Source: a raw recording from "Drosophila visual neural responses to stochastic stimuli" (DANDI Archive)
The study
The authors altered ion channel expression in single cell types of the fly motion-detection circuit to ask how the timing of excitatory and inhibitory inputs relates to the speed tuning of motion detection. Direction-selective T4 cells (light edges) receive excitation from Mi1 and Tm3 and inhibition from Mi4 and CT1.

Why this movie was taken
It is one of many recordings of Mi1 neurons in control and manipulated flies during visual stimulation. This living female Drosophila carries RNAi against the glutamate-gated chloride channel (GluCl) in Mi1. One greyscale two-photon panel (930 nm excitation) shows GCaMP6f in Mi1 in the optic lobe, brighter when calcium rises. The clip is an excerpt (raw frames 7603-8382 of 11576), 4 raw frames averaged per movie frame, about 0.31 s apart for 59.69 s, assuming 13 Hz (the series header says 3 Hz, taken as an error). Contrast is fixed; smoothing is 1 px. Frames appear already motion-corrected, which can leave black margins and jumps; bleaching is uncorrected. Scale, orientation and the stimulus shown are not recorded; stripes or uniform flicker are probably stray stimulus light. The excerpt was not chosen for its content.

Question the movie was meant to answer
How does calcium in Mi1 neurons vary over time during visual stimulation when GluCl is targeted by RNAi?

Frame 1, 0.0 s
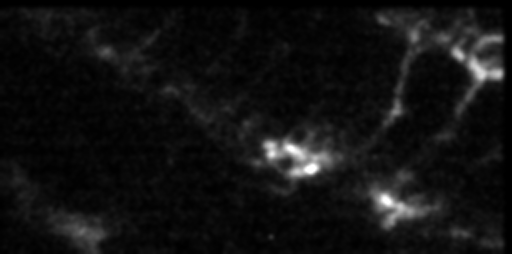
Mi1 neurons are columnar interneurons of the medulla that relay light-increment signals to the T4 motion detectors. Each sends a fibre through the neuropil, branching in several layers. Known physiology: L1 releases glutamate, which inhibits Mi1 through GluCl. A light increment hyperpolarises L1, lifts that inhibition and depolarises Mi1, so calcium rises and its deep terminals release acetylcholine onto T4. RNAi against GluCl removes much of this direct sign-inverting input, yet in other work knocking GluCl down in Mi1 alone left its responses to light increments not significantly changed, apparently because parallel pathways, including GABA receptors, also carry them [PMC6845231]. The recording tests how Mi1 calcium then varies over time.

At this moment, Mi1 processes differ widely in GCaMP6f signal. Two compact, knotted arbors are brightest and lie along one oblique layer, whose remaining stretch is only faintly visible; a dim patch farther off may be a deeper layer. On the outer side, thick branches fork around a dark gap and thin fibres descend from them toward the arbors. These branches are probably upper-layer Mi1 arbors, though a soma rim cannot be excluded from one frame. The bright arbors may hold more calcium, but indicator expression or a better position in the focal plane would look the same. One frame gives no baseline, so neither a response nor a knockdown effect can be read yet.

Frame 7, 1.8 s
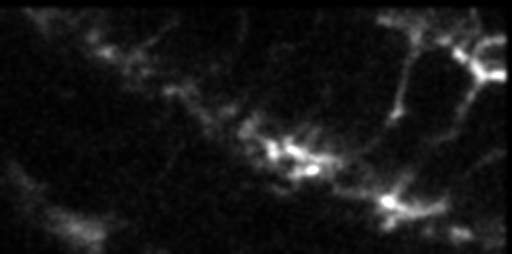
Mi1 calcium probably begins to rise across columns and layers between 1.5 and 1.8 s. Signal dips slightly at 0.9 s, then the faint stretch of the oblique layer fills in, the arbor beyond the second appears, and the second arbor's lateral branch gains roughly three quarters over its starting level. The probable deeper layer rises too, by about a third, and the upper-layer branches brighten, although these also swing up and down from frame to frame. A rise shared by so many columns is what a light increment seen by all of them could produce, and GCaMP6f is fast enough to show one within a few hundred milliseconds.

The second arbor also gains a sharply defined side branch and a bridge to the first arbor. Slight brain movement through the focal plane could add to this, but thin processes also become visible simply because they hold more calcium-bound indicator. A coordinated gain in several layers favours calcium as the main cause, provided the rise lasts beyond these few frames. Without stimulus timing, neither light increment nor GluCl knockdown effect can be assigned.

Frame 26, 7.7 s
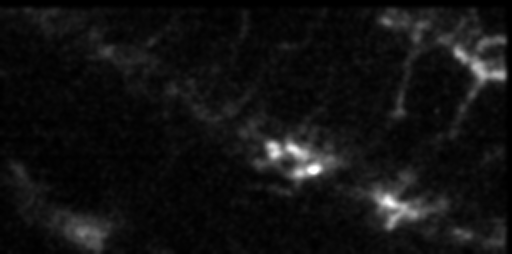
Mi1 calcium probably completes one whole response in this interval: a raised phase of about five seconds, then a fall shared by many columns. From 1.8 s the M5-like oblique layer keeps gaining until roughly 5.5 s, dips for a few tenths of a second near 5.8 s, and stays high to about 7 s. Between 7.1 and 7.7 s the signal then drops. The arbor beyond the second loses about two thirds of its signal and the second arbor's lateral branch about half, measured from 6.8 s, and the probable deeper layer loses about a third. The upper-layer branches fall with them.

The second arbor seems to change form, leaving a Y as its lateral branch fades, and the first arbor keeps its bright knots. Focus could do this, but a calcium fall would also hide thin or strongly responding branches while leaving the densest ones visible. The joint fall in three layers makes calcium the better reading, perhaps after a light decrement raised L1 glutamate release or removed excitation. With no stimulus record, the fall cannot measure residual GluCl inhibition.

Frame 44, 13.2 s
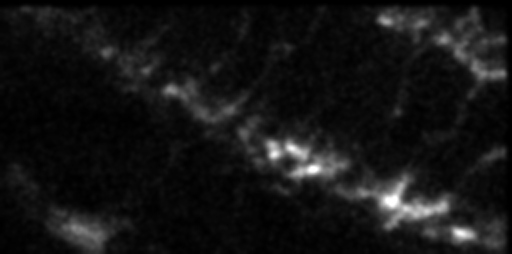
Mi1 calcium probably rises a second time, across columns and layers, between 11.4 and 13.2 s. M5 had stayed low and fairly flat from about 8 s, a low phase of some four seconds. By 11.7 s the first arbor and its dim neighbours brighten, the second arbor follows within about 0.3 s, and by 13.2 s the second has regained its long branch and bridge and the arbor beyond it is bright. The probable deeper layer gains more than half its 11.4 s signal. This onset comes about ten seconds after the first, as a repeating light step would make it, although two onsets are too few to prove a rhythm. The same branches return as in the first high phase, which favours recurring calcium over a chance focal shift.

The upper branches behave less steadily: bright at 8.6 s, they sink to their lowest level at 11.4 s and recover only in part. Focus, or calcium local to that layer, may differ there. These branches merge into the descending fibre, as an Mi1 upper-layer arbor does (M1 in known anatomy). The rise may follow a light increment acting through residual GluCl or other inputs, but no knockdown effect can be read.

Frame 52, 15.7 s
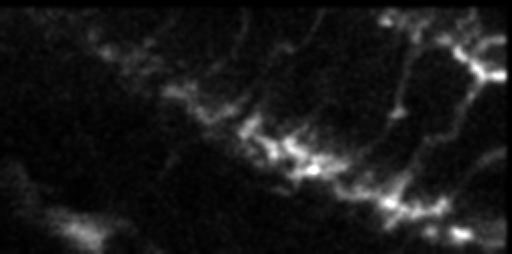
Mi1 calcium probably stays high through this interval, in the second raised phase, and several columns climb further by 15.7 s. The branches nearest the outer side gain most, but the first M5 arbor, its dim neighbours and the arbor beyond the second also brighten, and so does the far patch. Only the second M5 arbor is steady or slightly dimmer, as if it were already near its maximum. The descending fibre can now be followed almost to that arbor, suggesting that both belong to one columnar Mi1 neuron. This supports reading the outer junction as an M1 arbor, with the shared layer probably M5 and the far patch probably M9-10, from known Mi1 anatomy.

L1 contacts Mi1 in both M1 and M5, so a light-driven rise should reach both, and across the field it appears to. The M1 junction and a neighbouring beaded fibre gain sharpness as well as signal, so improving focus on the upper columns probably adds to their unusually large change. The brief dip at 14.8 s touches all layers and coincides with a sideways jump, so movement probably contributes to it. Nothing here isolates residual GluCl.

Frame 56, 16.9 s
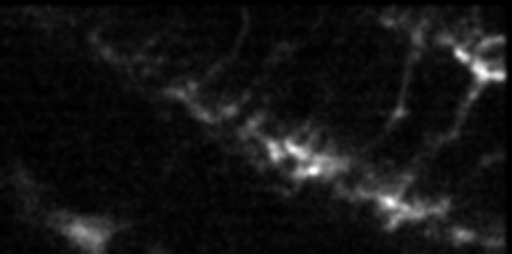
Mi1 calcium probably starts to fall across columns after 16.3 s, ending a second raised phase that had lasted about five seconds. The signal first peaks at 16.0-16.3 s in M5, in the M1 junction and in the probable M9-10 patch. By 16.9 s the bridge between the two main arbors has lost more than half its signal, the dim neighbours and the arbor beyond the second have faded strongly, and the M9-10 patch has lost about a quarter since 16.0 s. The densest knots of the first arbor persist. This repeats the pattern of the 7 s fall about ten seconds later, so a recurring stimulus change is a good explanation.

In intact flies a light decrement would make L1 release more glutamate, which inhibits Mi1 through GluCl; loss of excitation would lower calcium too. The compartments do not fall in perfect step: the M1 junction dims at 16.6 s and partly recovers by 16.9 s as M5 fades further. Movement may cause that flicker, or calcium may clear at different rates in different layers. The fall still cannot be credited to residual GluCl.

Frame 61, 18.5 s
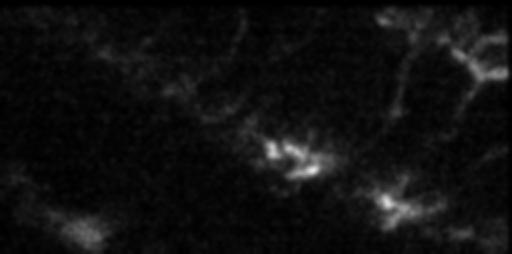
Mi1 calcium probably completes its fall by 18.5 s, with the upper compartments following the second M5 arbor by about a second. The second arbor and the column beyond it had already dropped at 16.6 s. The first M5 arbor, the beaded fibre and the probable M1 junction are still strong at 17.2-17.5 s, and then all weaken, along with the dim M5 neighbours and both descending fibres. The probable M9-10 patch declines steadily, losing nearly a third of its 16.9 s signal. A fall that ends in all three layers fits a light decrement, acting through residual GluCl or simply reduced excitation, better than a shift that leaves one layer for another.

The lag between columns is long for electrical spread within a neuron, so it more likely reflects differing local inputs, slow calcium clearance or a small focal shift. One lower limb of the first arbor becomes better defined and a small process near M1 gains signal as its neighbours fade, so focus still contributes to details. Without stimulus timing or a control, residual GluCl inhibition cannot be measured.

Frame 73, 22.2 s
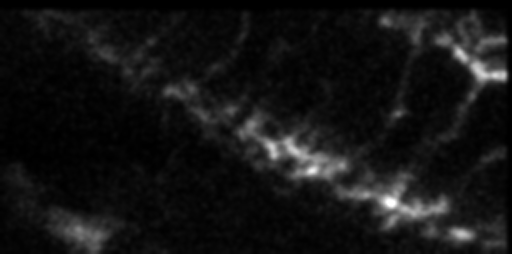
Mi1 calcium probably rises for the third time between 21.5 and 22.2 s, after a low phase of about four seconds. Both main M5 arbors, the bridge, the dim neighbours, the arbor beyond the second and the M1 junction all gain signal, most of it by 21.8 s, and the probable M9-10 patch climbs by about half. Onsets near 1.8, 11.7 and 21.8 s are spaced by about ten seconds, with signal high for about half of each cycle. That regularity, shared by columns and layers, makes a repeating visual stimulus the likeliest cause: alternating light and dark steps of about five seconds each would give it. In other work 5 s full-field flashes drive Mi1 calcium up at light onset [PMC6845231], so the raised phases are probably the light phases.

The second arbor's side branch and bridge reappear with sharp outlines, as they did at 13.2 s. The same branches recur at each onset, as repeated filling with calcium-bound indicator would make them. The first arbor's densest knots recover only to about their 18.5 s level, so they are losing signal slowly from cycle to cycle, perhaps by focal drift. The beaded fibre gains little. No knockdown effect follows without a control.

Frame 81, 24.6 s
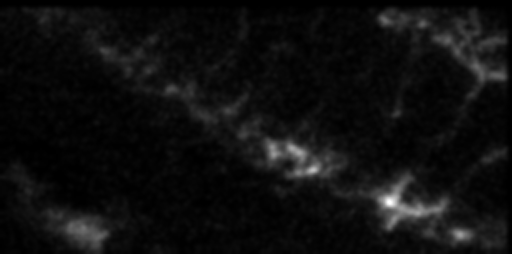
Mi1 calcium probably remains in its third raised phase throughout, although the signal flickers strongly. It drops by 22.5 s, recovers to a broad high around 22.8-23.7 s, then dips again by 24.6 s. At the high, dim M5 neighbours brighten together and faint fibres appear above several columns. Through the dips, the second M5 arbor and the arbor beyond it stay well above the low level they had at 21 s, so the underlying response has not ended.

At 24.6 s the M1 junction, its descending fibre, the dim neighbours and the bridge lose most, while the second arbor's upright branch stays well defined. The probable M9-10 patch also dips, losing over a quarter of its 23.7 s signal. Because all layers dip and return within about a second, these swings look different from the slow rise and fall. Brief movement through the focal plane could cause them, as could short changes in visual drive; nothing here separates the two. They are too brief and uneven to be read as a light decrement acting through GluCl, and they give no measure of the knockdown.

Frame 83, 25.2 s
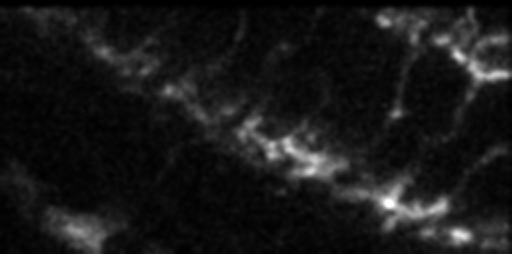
Mi1 signal rebounds in all layers by 25.2 s, showing that the 24.6 s dip was a brief interruption of the raised phase and not the end of the response. The second M5 arbor and the arbor beyond it recover mostly by 24.9 s. The first M5 arbor starts filling in then, and gains a continuous strand toward its dim neighbours in the next 0.3 s. The M1 junction is still weak at 24.9 s and then nearly doubles, with both descending fibres. The probable M9-10 patch rises by about half from its dip.

The recovery over about 0.6 s is within reach of GCaMP6f, so renewed excitation could contribute. However, thin fibres above several M5 arbors become traceable, as does a faint one below M5, probably an axon heading deeper, and the second arbor's upright branch weakens slightly as its lateral branch strengthens. Such details suit a small focal shift as well. Whichever dominates, the neurons return to the high level they held before, so no separate light increment and no knockdown effect need be inferred.

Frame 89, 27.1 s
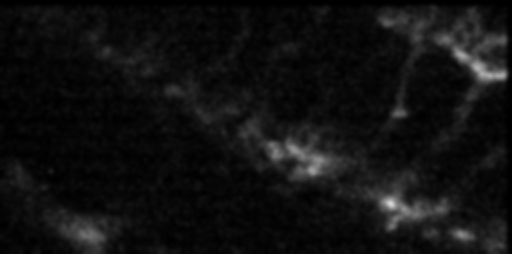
Mi1 calcium probably falls for the third time, between 26.5 and 27.1 s, about five seconds after the 21.8 s onset and ten seconds after the previous fall. The second M5 arbor begins to drop at 26.8 s, and by 27.1 s the bridge, the dim neighbours and the arbor beyond it have lost much of their signal. The probable M9-10 patch loses about a third. A shared fall that arrives on schedule fits the dark phase of a repeating stimulus, with L1 glutamate acting through residual GluCl, or excitation simply ending. The descending fibre below the M1 junction also becomes broad and blurred, so some tissue movement is superimposed.

Within the preceding high phase the layers change out of step. The second arbor's hub and upright branch peak at 26.5 s, while the junction is brightest at 26.8 s. At 25.5 s the junction's kinked fibre can be followed faintly to that upright branch, strengthening the case for one Mi1 neuron. The junction itself falls less than M5, so its calcium may be governed partly by other inputs, or its position in focus may be changing. The fall gives no measure of knockdown.

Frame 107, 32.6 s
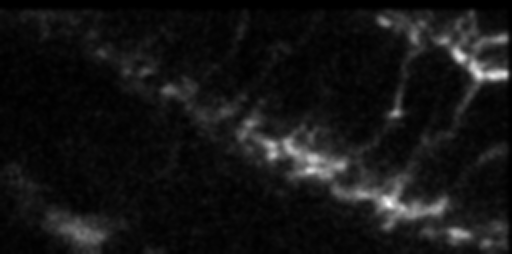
Mi1 calcium probably completes a low phase of about four and a half seconds, then rises for the fourth time between 31.4 and 32.6 s. The trough at 29.8 s touches M5, the M1 junction and the beaded fibre, and the probable M9-10 patch is also low. From 31.7 s the first M5 arbor, the bridge and the second arbor's hub brighten abruptly. The second arbor's lateral branch, the arbor beyond it and M9-10 climb over the next half second or so. This onset again follows the last by about ten seconds, strengthening the reading of a repeating light step that reaches Mi1 through residual GluCl or other inputs.

The M1 junction and its fibre do not wait for it: they are already bright at 29.2 and 30.8 s, while M5 is low. Movement of the upper layer through focus could explain this, or calcium there may partly follow other inputs. The first arbor's knots, bright in early cycles, recover only in part, so slow focal drift or local change is added to the cycle.

By 32.6 s the kinked fibre runs to the second arbor's upright branch, the clearest support yet for one Mi1 neuron, and the beaded fibre curves toward the first arbor. Neither isolates a GluCl effect.

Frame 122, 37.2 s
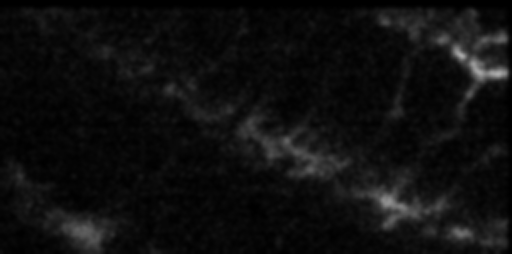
Mi1 calcium probably stays high for a further four seconds and then falls across columns and layers at 36.9-37.2 s. As before, the fall comes about five seconds after the onset and ten seconds after the previous fall. During the high phase the second M5 arbor is strong, with its hub and upright branch brightest near 34.5 s, and the M1 junction is bright as well. A dip at 35.7 s touches all layers, including M9-10, and recovers within about 0.3 s in the second arbor.

By 37.2 s both M5 arbors, their dim neighbours, the beaded fibre and much of M1 are weaker, and the probable M9-10 patch has lost more than a quarter of its 36.6 s signal. The first arbor keeps its general outline, as expected when the same branches lose calcium. This fits the dark phase of a repeating stimulus, through residual GluCl or reduced excitation. The second arbor loses its upright branch more than its lower limb, and the upper kinked fibre stays distinct, so branches differ in how deeply they are modulated, or focus shifts slightly.

At 35.7 s the beaded fibre runs obliquely toward the first arbor, strengthening their link. No knockdown effect can be isolated.

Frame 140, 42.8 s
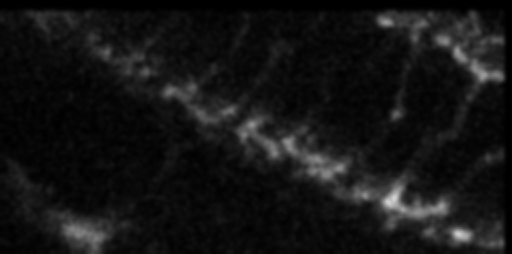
Mi1 calcium probably rises for the fifth time from 41.8 s, again about ten seconds after the previous onset. Signal first sinks through 38.2 s, rebounds partly at 39.1 s in the first M5 arbor and M1, and reaches its lowest level at 40.6 s. Both M5 arbors, their dim neighbours and the arbor beyond the second then brighten together, most sharply at 41.8 s, dip at 42.5 s and are higher still at 42.8 s. The probable M9-10 patch takes part, about doubling between 40.6 and 42.8 s. The second arbor keeps its hub, lower limb and lateral branch through the rise, so signal is changing within the same processes. The light phase of a repeating stimulus fits this well.

The 42.5 s dip touches M1, M5 and M9-10 alike, and is deepest in the first arbor and the M1 junction. It may be brief movement on top of the response. The M1 junction also rises only weakly above levels it already had at 39-40 s, so it follows the cycle less closely here than M5 does. The beaded fibre is traced almost to the first arbor at 39.1 and 41.8 s, reinforcing their pairing. Without stimulus timing or controls, no knockdown effect follows.

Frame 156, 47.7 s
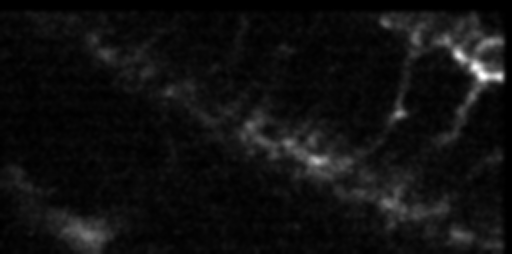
Mi1 calcium probably holds a raised phase until 46.5 s, then falls through M5 and M9-10 by 47.7 s, about five seconds after the 41.8 s onset. The second arbor loses its hub, upright branch and lateral branch, the dim neighbours and the arbor beyond it fade, and the probable M9-10 patch loses about 40% of its 46.2 s signal. This fits the end of a light step, through residual GluCl or reduced excitation.

The M1 junction dips with M5 by 47.1 s but recovers to its earlier level by 47.7 s, while its kinked fibre becomes slightly brighter than before. It therefore does not sustain the fall, although it probably belongs to the same neuron as the second arbor. Focus moving onto M1 could explain this, as could calcium governed locally by other inputs.

The high phase does not decay while it lasts; M9-10 is brightest late, at 45.8 s. In intact Mi1, responses to 5 s flashes peak early and decay to a plateau within about two seconds [PMC6845231]. The difference could come from the knockdown, the stimulus or movement noise, and cannot be assigned without a control.

From 46.2 s the beaded fibre can be followed to the first arbor, the best evidence yet that they are one cell.

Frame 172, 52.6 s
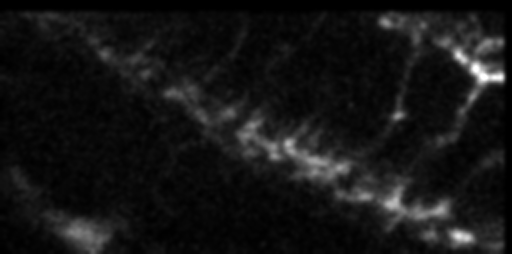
Mi1 calcium probably rises for the sixth time between 51.7 and 52.6 s, ending a low phase of nearly five seconds in M5. Both main arbors, the dim neighbours, the arbor beyond the second, the M1 junction and the beaded fibre brighten together, and the probable M9-10 patch gains about half. The branches that return are those seen in the previous raised phase. Onsets near 1.8, 11.7, 21.8, 31.7, 41.8 and 52.0 s recur every ten seconds with little scatter, and the signal is high for about five seconds each time. Spontaneous rhythm or recurrent brain movement would have to be equally regular and reach every layer, so a repeated light step is much the likeliest cause. Residual GluCl or parallel inputs could carry it.

During the low phase, the M1 junction varies widely: bright at 48.0 s, again at 49.5 s together with the beaded fibre and one knot of the first arbor, and briefly at 51.4 s. The second M5 arbor stays low through all of these. Focus on the upper columns may be fluctuating, or these processes may hold calcium independent of the shared cycle. The first arbor now returns as a branched strand rather than its early knots, so slow change in focus is likely there. No knockdown effect follows.

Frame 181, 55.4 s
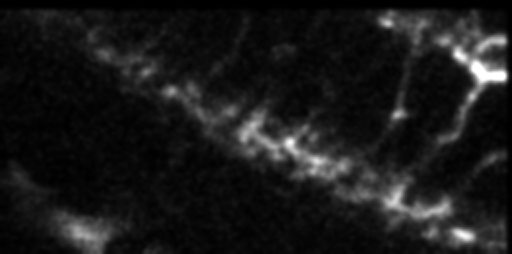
Mi1 calcium probably remains in its sixth raised phase, and climbs further in all layers by 55.4 s. The M5 arbors keep the signal regained at 52.6 s and add to it, the dim column next to the first arbor brightening most, at 55.1-55.4 s. The probable M9-10 patch also rises, by about a third. The largest absolute gain is in one column's probable M1 arbor, whose junction brightens strongly by 55.1-55.4 s along with a neighbouring curved branch and the kinked fibre. There is still no early peak followed by decay, so the response builds or holds through the light phase, if that is what this is.

The second M5 arbor, probably the same neuron as the junction, hardly gains after 54.5 s. Its upright branch strengthens at 54.5-54.8 s, before the junction, while the bridge toward the first arbor weakens. The kinked fibre also becomes sharper, and another fibre near M5 becomes easier to trace from 54.8 s. Focus settling on these upper processes therefore probably adds to a shared calcium rise, though calcium local to M1 remains possible. Neither reading isolates a GluCl effect.

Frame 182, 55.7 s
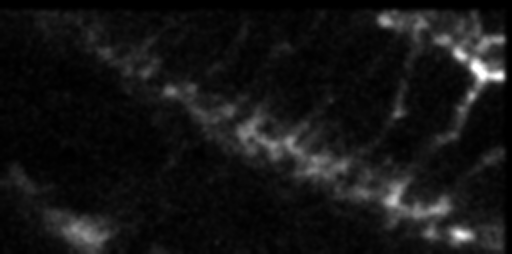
Mi1 signal dips within about 0.3 s in every layer, by unequal amounts. The first M5 arbor and its dim neighbours lose about a third, the second M5 arbor and the probable M1 arbor about a fifth, and the probable M9-10 patch slightly less. In M5, the compact knot between the first arbor and the next column dims strongly, while the surrounding strands largely keep their layout. The junction and second arbor, probably parts of one neuron, fall by the same fraction.

A preserved layout with a shared drop would suit a small calcium fall, and GCaMP6f could begin to show one this quickly. However, the raised phase is less than four seconds old, whereas earlier ones lasted about five, and M5 stays far above its low-phase level. The strands and beaded fibre also look softer, as slight movement would make them. Brief flicker of this kind has interrupted earlier raised phases too, at 24.6 and 35.7 s, and was followed by recovery. A one-frame dip is therefore not evidence of a light decrement and says nothing about knockdown.

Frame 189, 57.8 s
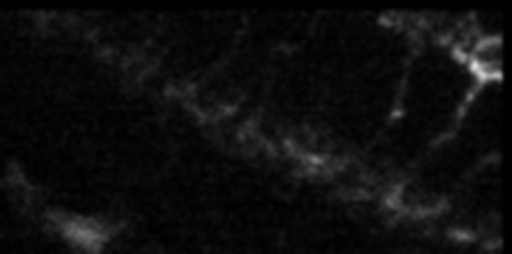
Mi1 calcium probably falls for the sixth time, at 57.2 s, again about five seconds after the onset and ten seconds after the previous fall. The 55.7 s dip was brief: the second M5 arbor recovers at 56.0 s, then the first arbor, the bridge and the beaded fibre by 56.3 s, and M1 and M9-10 are high at 56.9 s. Between 56.9 and 57.2 s the second arbor, the dim neighbours and the arbor beyond lose about half their signal, and they continue down to 57.8 s. The second arbor largely keeps its hub, upright branch and lateral limb as it fades, which suits falling calcium. The end of a light step, through residual GluCl or lost excitation, explains this well, and the ten-second rhythm is upheld.

The M1 junction also drops by about a quarter at 57.2 s, holds until 57.5 s, and has roughly halved by 57.8 s. The probable M9-10 patch falls more gradually, losing about 40% by then. At 56.6 s the kinked fibre again reaches the second arbor, so one Mi1 neuron probably dims fastest in M5. Layers may differ in how quickly calcium clears, or focus may add to the lag. No knockdown effect can be separated.

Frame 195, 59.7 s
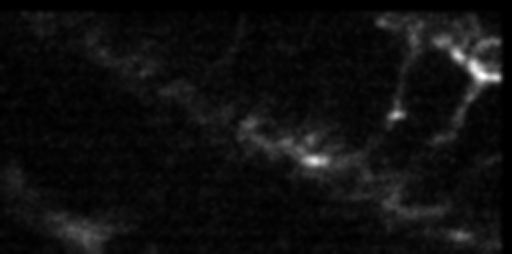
Mi1 calcium probably stays in its low phase, with an uneven brightening in a few processes at the very end. M5 changes little after 57.8 s, and the second arbor, the farther neighbours and the probable M9-10 patch are still low or slightly lower at 59.7 s, as expected less than three seconds into a low phase that has usually lasted over four. At 59.4 s the first M5 arbor, the M1 junction and the beaded fibre all dip, then brighten sharply within about 0.3 s. The beaded fibre curves into the first arbor at 59.1 s, and its swelling brightens with that arbor's knot, as expected if both belong to one Mi1 neuron.

This is not a new shared response. The same upper processes also flared during earlier low phases, at 30.8 and 49.5 s, while the second arbor stayed low. The brightening M1 junction probably belongs to the second arbor's neuron, yet that arbor, its upright branch now lost, barely recovers. Joint brightening of the junction with the neighbouring neuron's fibre points to upper tissue moving into focus, although local calcium remains possible. The excerpt ends on this one-frame rise, so its persistence cannot be judged, and no knockdown effect follows.

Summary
Mi1 neurons relay light increments to T4. In intact flies, L1 glutamate inhibits Mi1 through GluCl, and a light increment lifts this inhibition, raising Mi1 calcium. Here RNAi targets that receptor in Mi1.

Mi1 signal switched between high and low phases in a regular cycle of about 10 s. It rose near 1.8, 11.7, 21.8, 31.7, 41.8 and 52.0 s, stayed high for about 5 s, and fell near 7.4, 17, 27, 37, 47 and 57 s. Many M5 columns took part in every cycle. In M5, high phases were about 1.2 to 4 times the low ones. The probable M9-10 patch followed each cycle too, at about 1.5 times, and neighbouring M1 branches followed less evenly. The same branches returned each time, in-plane movement did not track the cycle, and empty tissue did not brighten, so calcium is the best explanation. Briefer swings of 0.3 to 1 s are superimposed, with no settled cause. The first M5 arbor's knots and the second arbor's lower limb also faded steadily, while M9-10 and other M5 columns did not. Uniform bleaching cannot explain that; slow focal drift probably can.

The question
The movie answers this partly. Mi1 calcium in these GluCl-RNAi neurons is not steady: it probably alternates with a repeated stimulus, about 5 s high and 5 s low. In other work 5 s full-field flashes raise Mi1 calcium at light onset, and Mi1-specific GluCl knockdown left those responses not significantly changed, so responses surviving here are plausible [PMC6845231]. The high phases are probably light-on, but polarity and stimulus were not recorded. What GluCl knockdown changes is not answered: the movie has no internal control, no measure of remaining receptor, and no stimulus timing. A separate control excerpt showed no such 10 s cycle, but it may have had a different stimulus, so it is no fair comparison.

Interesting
1. Raised phases climbed over about two seconds and then held, with no early peak. Intact Mi1 responses to 5 s flashes peak and decay to a plateau within about 2 s [PMC6845231]. The knockdown could reshape the response, or the stimulus and movement could hide a peak. Confidence is low. Control and knockdown flies shown the same timed flashes would test it.

2. One M1 junction, probably in the same neuron as the second M5 arbor, followed the cycle weakly. Its signal was almost equal in high and low phases in the third and fifth cycles, and it recovered at 47.7 s while M5 fell. Layers might hold local calcium, but focus could do the same, because the junction often flickered with a neighbouring neuron's beaded fibre. Fast volumetric imaging with a calcium-insensitive red marker in Mi1 would separate these.

3. The beaded fibre carries a swelling between M1 and M5 that stays in place all movie. It could be a synaptic or mitochondria-rich site, or simply a bend crossing the focal plane. Its presence is fairly sure, its function a guess. Connectome reconstructions, and synaptic or mitochondrial markers, could identify it.

